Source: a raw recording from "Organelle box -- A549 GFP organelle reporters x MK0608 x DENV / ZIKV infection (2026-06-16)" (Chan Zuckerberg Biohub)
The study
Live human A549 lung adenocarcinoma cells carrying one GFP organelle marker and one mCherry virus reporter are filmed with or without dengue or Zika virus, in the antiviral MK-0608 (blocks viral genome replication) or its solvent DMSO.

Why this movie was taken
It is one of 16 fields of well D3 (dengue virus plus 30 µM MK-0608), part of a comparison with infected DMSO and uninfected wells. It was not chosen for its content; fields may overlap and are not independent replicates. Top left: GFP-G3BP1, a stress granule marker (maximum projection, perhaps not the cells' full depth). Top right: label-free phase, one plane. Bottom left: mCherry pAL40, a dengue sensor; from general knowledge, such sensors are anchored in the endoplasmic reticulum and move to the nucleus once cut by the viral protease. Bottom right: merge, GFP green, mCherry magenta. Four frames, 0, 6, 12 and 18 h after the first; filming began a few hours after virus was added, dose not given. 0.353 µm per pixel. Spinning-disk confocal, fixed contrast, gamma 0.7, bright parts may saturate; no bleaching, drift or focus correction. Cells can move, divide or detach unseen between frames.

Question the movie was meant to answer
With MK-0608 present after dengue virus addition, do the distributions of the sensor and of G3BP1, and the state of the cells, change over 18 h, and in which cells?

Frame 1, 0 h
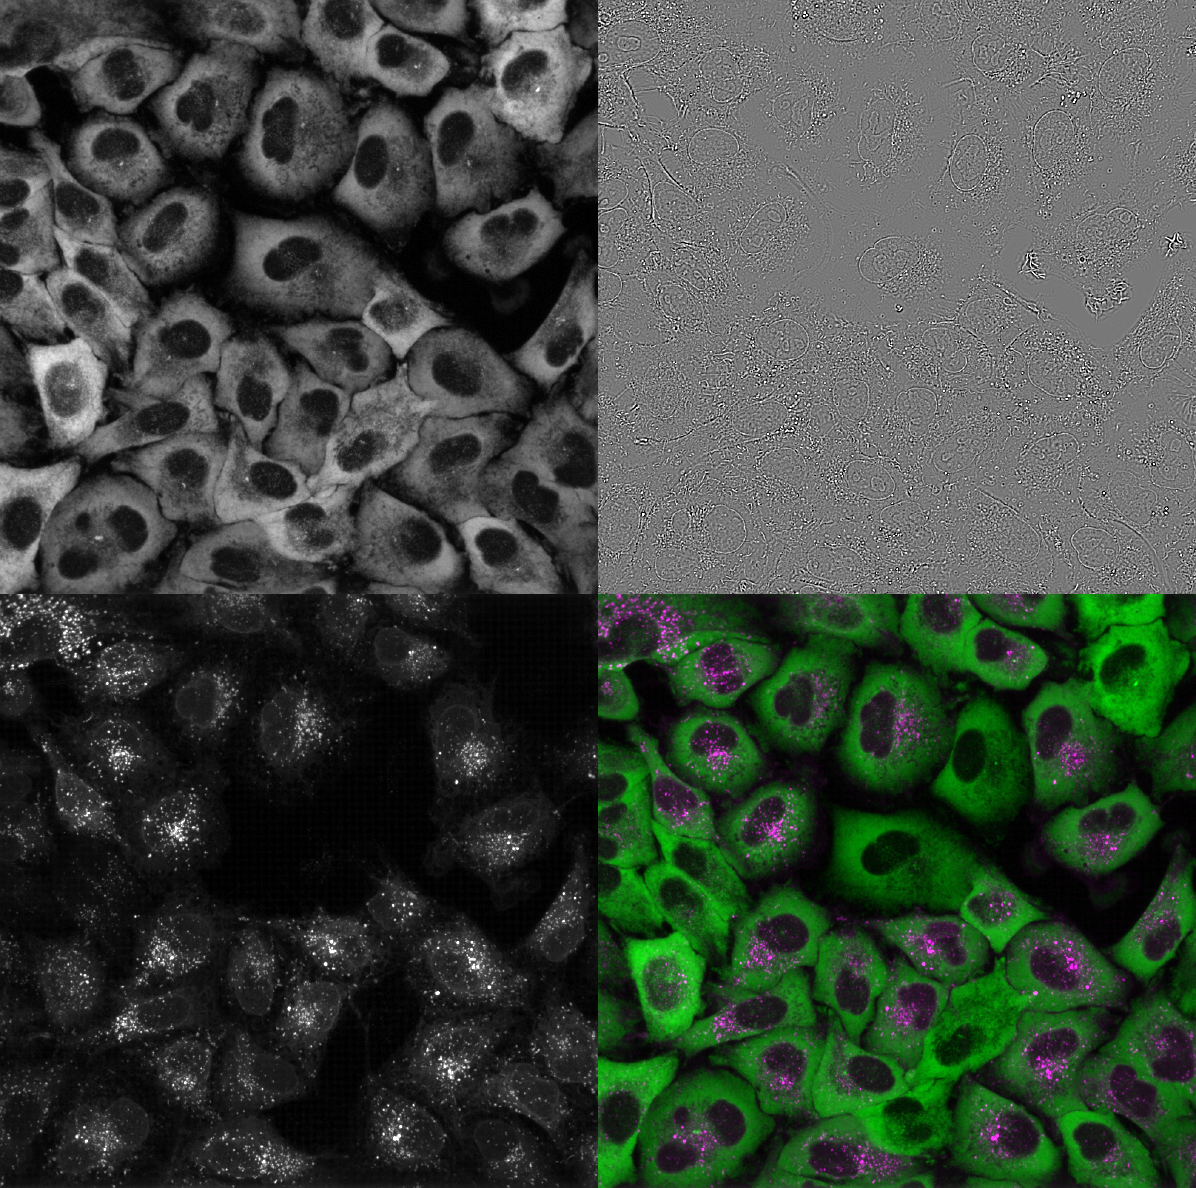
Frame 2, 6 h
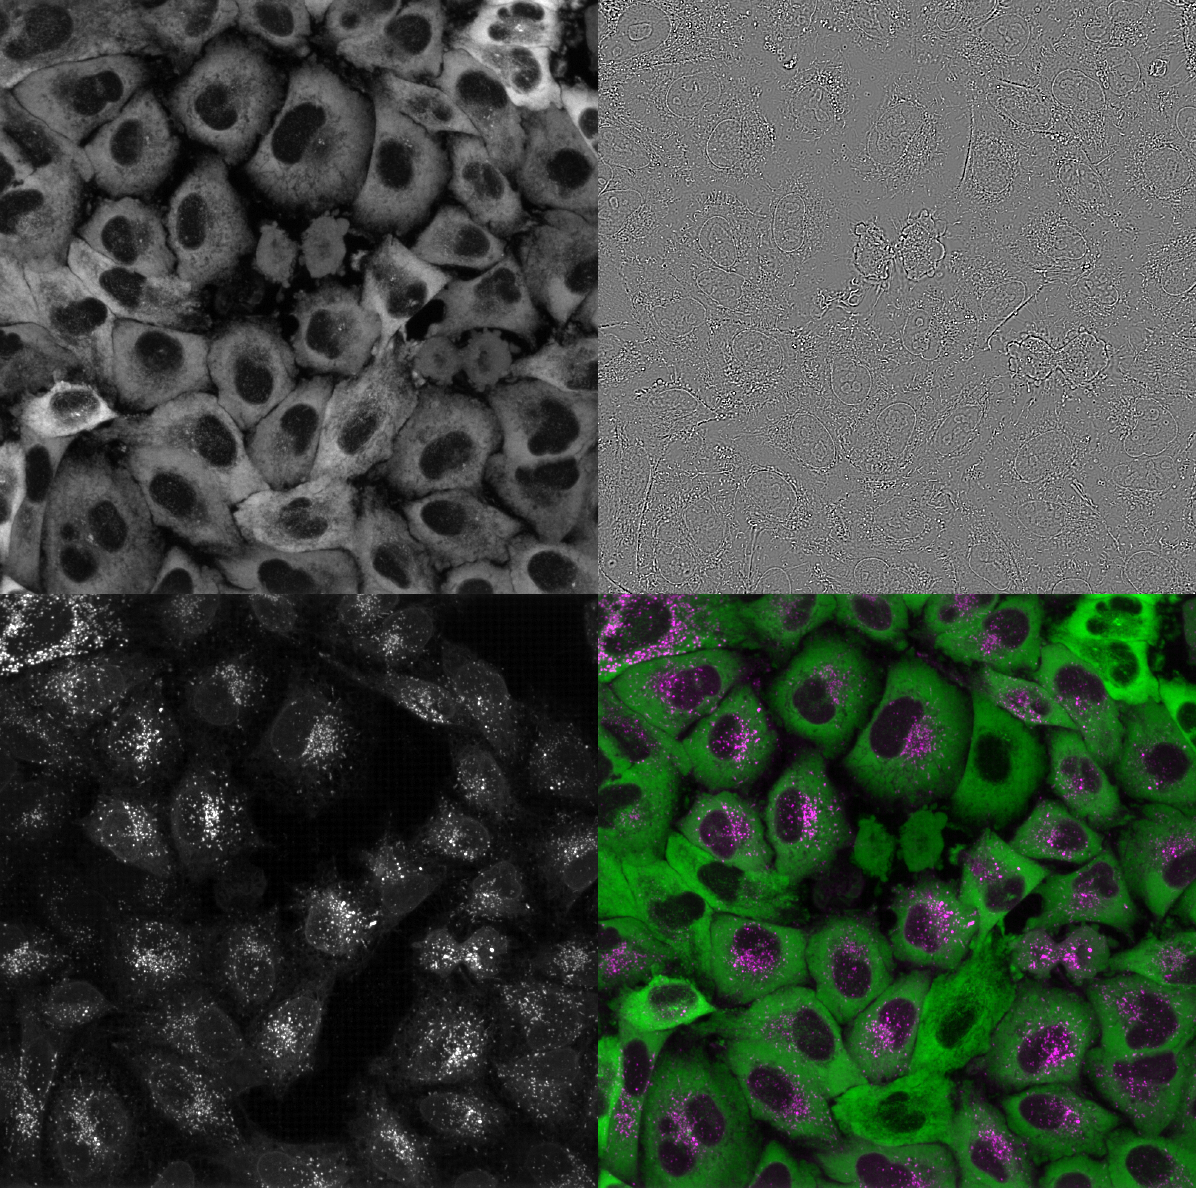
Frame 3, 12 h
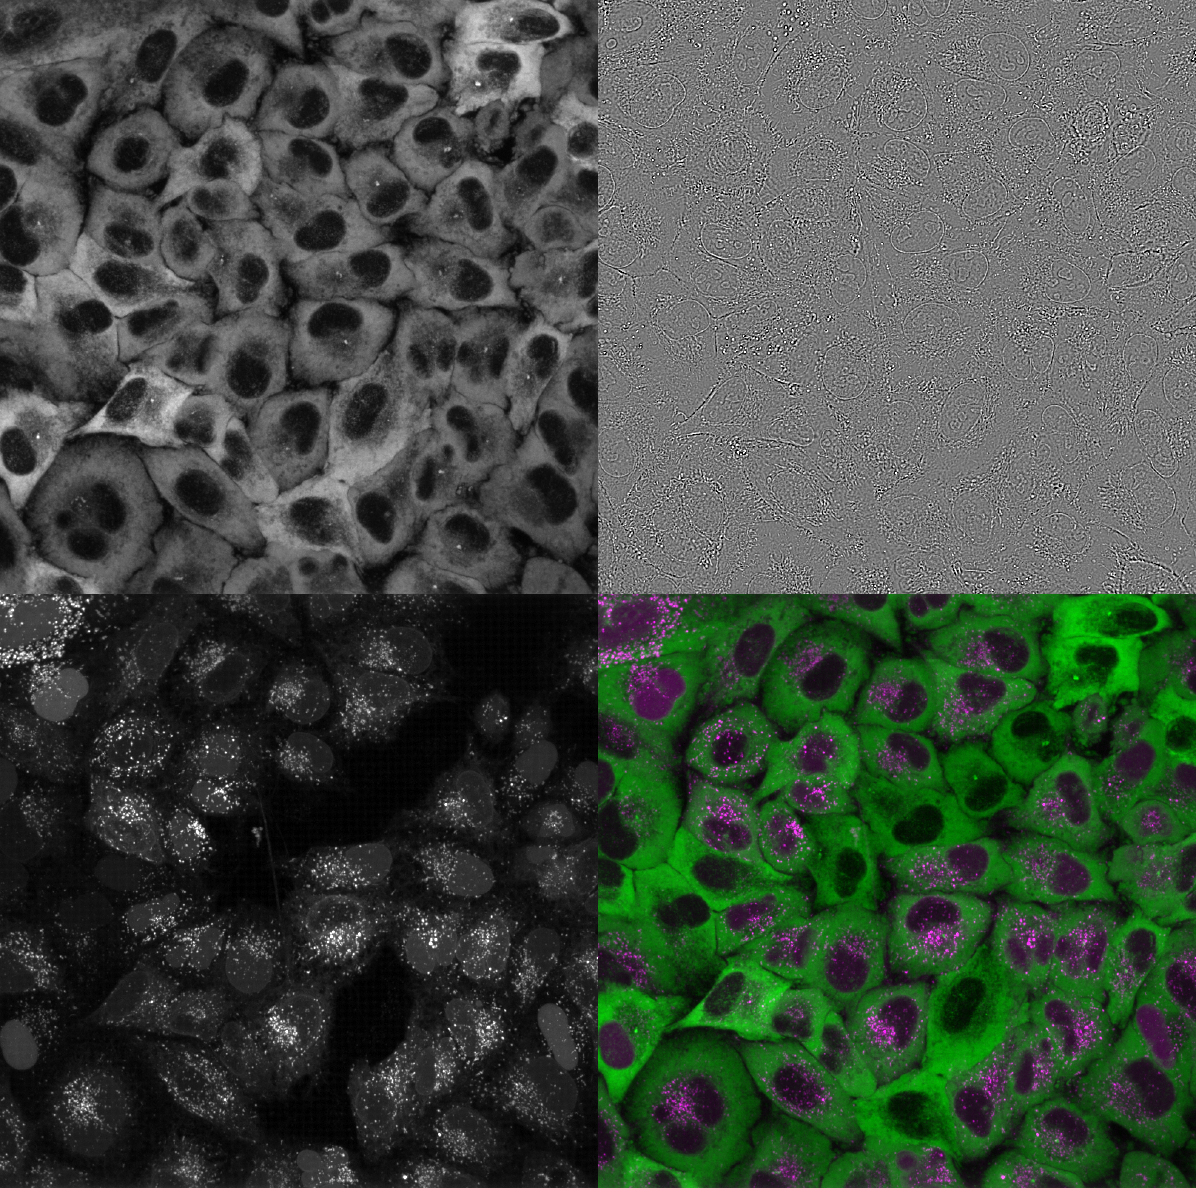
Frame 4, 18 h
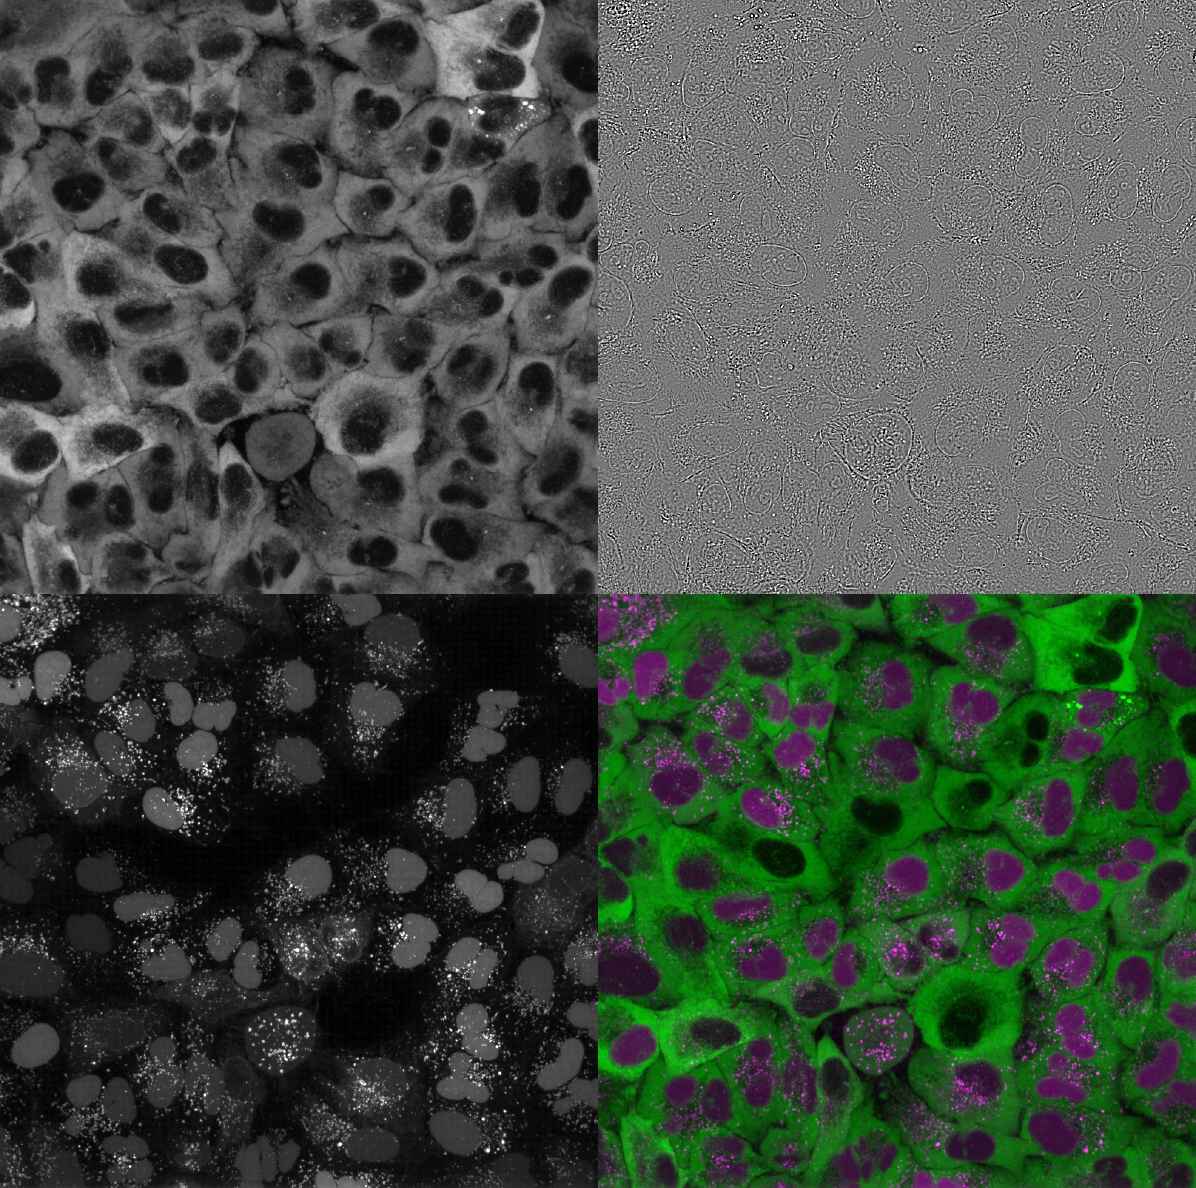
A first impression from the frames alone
A lone cell with many G3BP1 granules and a sensor-filled, lobed nucleus. Seen: at 18 h one cell has many bright cytoplasmic G3BP1 granules, while neighbours with equally filled nuclei keep G3BP1 diffuse. Known: G3BP1 condenses into stress granules when untranslated mRNA accumulates, and dengue usually suppresses this. Per the notes, several cells in each solvent-treated infected field have granules by this time. Inference: the granules may mark a late stage of infection that MK-0608 postpones. The cell may also be a recent daughter, so stress after division is an alternative, and one granule-bearing uninfected cell elsewhere shows that virus is not required.

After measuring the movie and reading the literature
One drug-treated, dengue-exposed cell forms stress-granule-like spots
In one field of dengue-exposed, drug-treated lung cells, a single cell at 18 h packs a stress-granule protein into bright spots while roughly fifty nuclei around it with similar infection signal show no such cell, which resembles the sporadic granules already described for dengue.

Not testable here: whether the spots contain RNA or eIF3, whether virus causes them, and whether the drug alters them, as there is one well per condition and a frame only every 6 h.

At 18 h one cell at the upper right of the main field, among about 52 sensor-filled nuclear objects, has its G3BP1 drawn into bright cytoplasmic granules around a lobed, sensor-filled nucleus. The granules are real: 16 measurable spots, three at full scale, not shared with mCherry puncta, and none at that place at 12 h. Saturated GFP pixels rose from 5 to 44; a looser brightness measure did not detect the change (105, then 93). Projection may blur which cell layer holds a spot but would not make a set of spots within one outline.

The first reader proposed a late stage of infection postponed by MK-0608. In the one dengue + DMSO field opened, at least three cells have granules at 12 h and about 8-10 at 18 h, some with large perinuclear masses. Three drug-treated fields hold 1, 0 and 3 such cells at 18 h, and two uninfected fields none, with one edge cell at 6 h. These counts, by eye and unblinded, suggest that granules are commoner with infection and fewer with the drug. Similar sensor filling is reached at 12 h without and 18 h with the drug (56 and 52 objects), but three cells against one cannot show a shift.

'Late stage' is unproven. This cell's nuclear sensor (0.167-0.181) is below that of its granule-free neighbour (0.191-0.198). A D_3_14 cell had granules at 12 h with a barely filled nucleus and none at 18 h. On the other side, one D_3_7 granule cell has a bright nucleus, and at least one C_3_3 cell appears to keep granules for 6 h, so transience holds for one cell only. The brightest D_3_7 granule cell is sensor-dark and cannot be judged. Recent division remains a rival: a pair preceded this cell and one in D_3_7, though untracked.

The record reports no result. In print, dengue-infected Huh7 cells form few, sporadically oscillating stress granules (PMC5225315), and about 10% of Zika-infected Huh7 cells have TIA-1 granules (PMC6613768). What is left as new is the setting: A549, live G3BP1 with a protease sensor, and a polymerase inhibitor. I judge it a further case of a known kind. Next: score all fields blind by nuclear sensor level, image every 10-15 min, stain for eIF3 and dsRNA.

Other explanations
(a) Stress linked to recent division, with infection incidental or helping: about 20%. For: a ruffled pair at that place at 12 h; in D_3_7 one granule cell at 18 h lies where a pair of small rounded sensor-filled cells sat (2 of the 4 granule cells seen at 18 h in D3, lineage unproven). Against: other pairs in infected and uninfected fields lack granules, and a C_3_3 granule cell (x 85, y 120) looked interphase 6 h before. (b) Virus-independent granules, local culture or imaging stress: about 15%. For: one uninfected A_3_6 cell at 6 h, and the brightest D_3_7 granule cell has no sensor signal. Against: 0 cells at 18 h in two uninfected fields against about 8-10 in C_3_3. (c) GFP-G3BP1 aggregates, lysosomal material or pre-death clumping: about 10%. For: C_3_3 also has compact perinuclear G3BP1 masses and a blebbing cell, and G3BP1 is tagged, possibly overexpressed. Against: discrete spots off the sensor puncta; brighter-GFP neighbours lack them. (d) Camera, projection or bleed-through artefact: below 1%. (e) MK-0608 toxicity: unlikely; 0 cells in uninfected, drug-treated B_3_6, one field only.

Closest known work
Nearest: PMC5225315 (Roth 2017, opened, passages read): dengue in Huh7 induces 'few sporadically oscillating SGs' (citing the group's earlier work, not opened); found no eIF3B granules in fixed dengue-infected Huh7; arsenite-induced granules are suppressed more with more NS5. Same: rare granules among many infected cells. Differs, and all that is left as new: A549, live G3BP1 with a protease sensor, and MK-0608. PMC6613768 (opened, passages read): about 10% of Zika-infected Huh7 cells have TIA-1 granules at 24 h without added stress; other virus, fixed cells. PMC9640912 (opened, passages read): an ER-anchored dengue protease reporter enters the nucleus from about 8 h after infection, half-maximal near 14 h; no stress granules in the passages read. PMC4862633 (not opened, abstract only): 7-deaza-2'-C-methyladenosine, which I take to be MK-0608, inhibits Zika replication. PMC8857493 (not opened, abstract only): flaviviruses disassemble stress granules through VCP-NPL4.

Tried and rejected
Low-threshold cluster counts mostly caught normal perinuclear dots and texture. Pixels above 0.3 over background were dropped as evidence: they did not separate the main movie's granule cell (105 at 12 h, 93 at 18 h) or the D_3_14 cell (48), and gave 170 in C_3_3 at 0 h, where no granule cell was seen; only C_3_3 at 12 and 18 h (417, 860) stood clear. The first filled-nucleus threshold also counted uncut sensor; the flatness criterion was better but still marks 25-51 dim objects in uninfected fields at 18 h (medians 0.109-0.112), so filled-nucleus counts are only comparative. The local cytoplasmic GFP value (0.244) includes granules and is not used. Lineage from the 12 h pair could not be proven. Rejected: bleed-through, and this cell having the strongest nuclear sensor. C_3_12, D_3_11, A_3_0 and B_3_0 were not opened (limit of five).

